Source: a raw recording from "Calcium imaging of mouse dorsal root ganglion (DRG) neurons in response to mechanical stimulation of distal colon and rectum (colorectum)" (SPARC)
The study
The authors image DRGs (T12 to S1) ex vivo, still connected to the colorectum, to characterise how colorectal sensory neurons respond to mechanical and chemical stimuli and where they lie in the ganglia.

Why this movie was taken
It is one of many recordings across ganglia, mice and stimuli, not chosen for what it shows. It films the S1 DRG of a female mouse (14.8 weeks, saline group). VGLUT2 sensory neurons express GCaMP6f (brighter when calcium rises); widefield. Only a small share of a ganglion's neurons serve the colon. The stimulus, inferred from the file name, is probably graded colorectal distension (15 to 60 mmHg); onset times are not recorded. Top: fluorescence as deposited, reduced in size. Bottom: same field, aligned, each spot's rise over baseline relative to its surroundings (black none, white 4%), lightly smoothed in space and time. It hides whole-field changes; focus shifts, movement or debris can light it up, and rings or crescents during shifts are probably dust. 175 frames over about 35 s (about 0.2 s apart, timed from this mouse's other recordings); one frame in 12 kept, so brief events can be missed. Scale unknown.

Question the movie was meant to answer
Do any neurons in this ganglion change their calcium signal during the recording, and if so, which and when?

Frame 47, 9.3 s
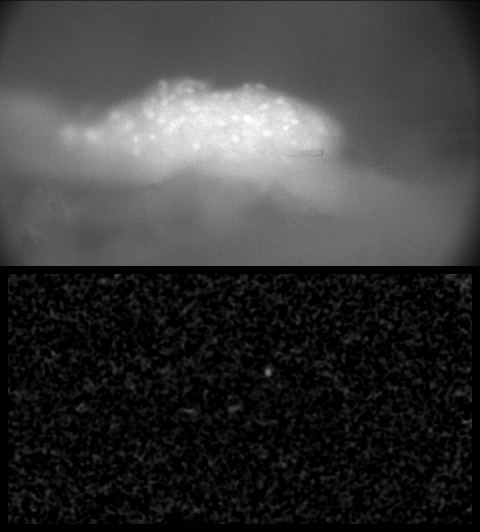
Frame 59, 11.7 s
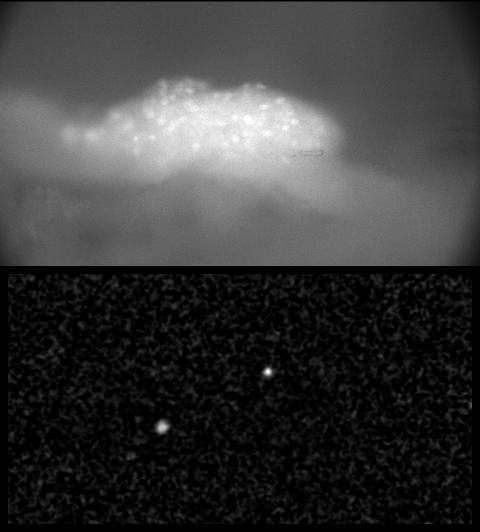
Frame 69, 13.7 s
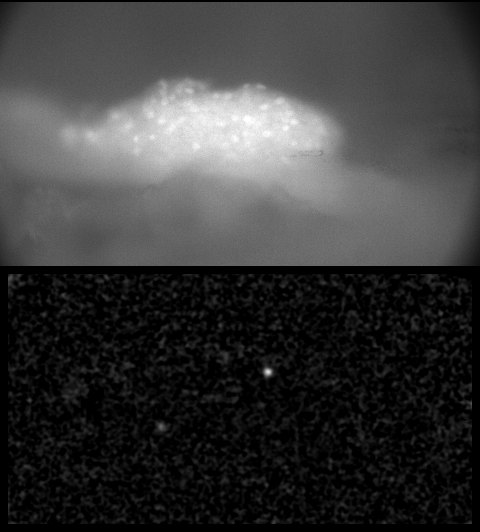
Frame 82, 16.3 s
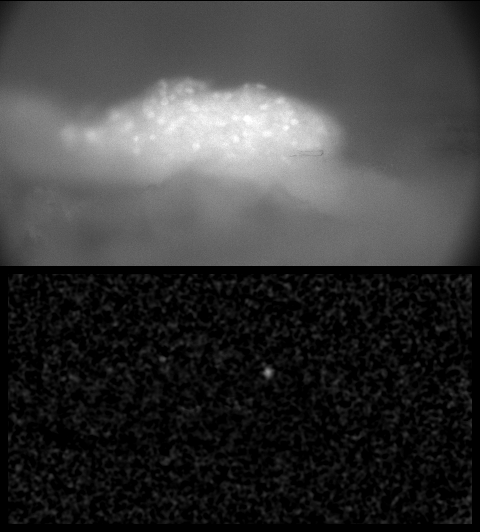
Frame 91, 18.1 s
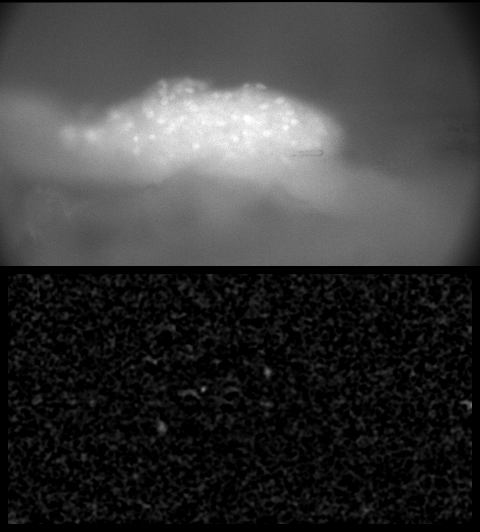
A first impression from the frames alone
One afferent is active in all four ganglion displacements and quiet before, between and after them. Seen: calcium rises at one fixed site within about half a second of each shift (about 5.0, 11.4, 17.9 and 24.4 s). It is lost by about the time of each return and is absent in the final rest. The rises and falls during held displacement cannot come from the movement itself. Known: muscular colorectal afferents encode distension, and few somata in a ganglion serve the colon. Inference: this is probably a distension-evoked afferent that answers even the smallest step. The cell does not lie under a distinct bright soma, so choosing cells by resting brightness would miss it.

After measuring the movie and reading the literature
A gut-stretch neuron answers all four distension steps
In one recording, one nerve cell in a mouse sacral sensory ganglion lit up in four of four periods when the tissue was shifted, probably by stretching the bowel, and stayed near rest in most of the remaining time; this matches a low-threshold stretch sensor that the same laboratory has already described.

Three tests that the causal claim needs cannot be run: a pressure log, a second distension of this ganglion, and receptive-field testing. The cause of this cell's activity is therefore inferred.

What is seen is one cell, low on the flank of an S1 ganglion still attached to the colorectum, active in four of four tissue displacements. The deposited movie appears already stabilised, so real movement was recovered from the black strip at its top edge plus the residual shift: four plateaus of about five seconds, growing from 0.7 to 7 pixels. With windows set by displacement alone, mean fluorescence rises 1.38, 2.25, 1.47 and 1.51%, with peaks of 3.4 to 5.8%. None of 151 spaced sham sites matches it.

The quiet is less clean than stated. It holds before, in two of three gaps and at the end, but a 1.5% transient runs into the first gap (full-gap mean 0.43%), and a weak bump precedes the first shift. In three of four steps the signal had mostly decayed before the tissue returned.

Could processing have made it? The difference panel smooths and subtracts a baseline, but the effect is present in the top panel, without temporal smoothing. Registration error would affect sham sites too, and would not rise and fall at constant displacement. Size reduction and out-of-focus light dilute the amplitude. Keeping one frame in 12 can alter burst shape and intervals, though not the step-long difference.

In the one shear movie of the same field the site is silent (flow minus rest -0.034 +/- 0.045%). Adding its own distension trace makes 65 frames cross threshold where none did, so a response of that size would have been seen; a different cell there rises 2.38% to flow and ignores distension. Among four other distension movies, one contains a four-step cell, and even that one does not return to baseline in two of three gaps; three have no clear case by eye.

The simplest account is known biology. The protocol is 15, 30, 45 and 60 mmHg in 5-s steps, and a cell answering all four but not shear is, by the authors' definition, a low-threshold muscular afferent. The nearest paper opened, PMC6513768, found 34.8% of S1 colorectal afferents in this class and no muscular-mucosal cells there. I give this about 80%; traction on nerve or another organ is the main rival (10%).

Left as new is only that this cell's response is not graded with step size and is late-weighted in the largest step. One cell, one trial, and possible defocus make that a lead. I claim nothing about other cells or ganglia.

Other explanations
1) Motion, focus or registration artefact (about 3%). For: locked to shifts; trace correlates with displacement (r=0.36) though more with on/off (0.62). Against: 0 of 151 spaced shams; changes at constant displacement; no grading; absent during shear jerks.

2) Muscular-mucosal afferent (about 5%). For: all four steps. Against: no shear response in 1 of 1 movie; class absent from S1 in the 2019 survey.

3) Afferent excited by traction on nerve, ganglion or a neighbouring organ (about 10%). For: locked to displacement, no receptive-field test possible. Against: as strong at 0.7 px as at 7 px; silent during the smaller shear jerks.

4) Spontaneous or unrelated firing (about 2%). For: bump at 3.2-3.6 s and transient at 9.85 s near the first return. Against: 4 of 4; best circular lags are -1 and 0 frames.

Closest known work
Nearest: PMC6513768 (opened). Same laboratory, indicator, 5-s steps and S1 ganglion, both sexes; 791 neurons; 34.8% of S1 afferents LT-muscular, no muscular-mucosal in S1. Same: the kind of cell. Differs: this is one more example; the passages I read do not describe non-graded calcium or within-step time course. What is left as new: only those two details, in one cell and one trial.

PMC7991386 (opened): same class definition and stimulus, male mice.

PMC3791392 (opened by keyword): stretch activates low-threshold rectal afferent endings in mouse colon; recorded at endings and not at somata.

PMC6288476 (search result only, a check, not opened): review of spinal afferents of colon and rectum.

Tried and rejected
Registration of the top panel alone as displacement: rejected, since the panel is already stabilised. Hand-chosen rest windows: replaced, because they left out decay tails and the 9.85 s transient; full-gap values are higher (0.43, 0.13, 0.02%), and the separation falls from 1.34% to 0.95%. Bottom panel as main evidence: rejected as smoothed and baseline-processed; it was used to locate the site, and the effect is present in the top panel. Spike counting: rejected, as one frame in 12 is kept. Counting L5 movies as replicates: rejected as motion-like. Dim soma as low expression: not shown.

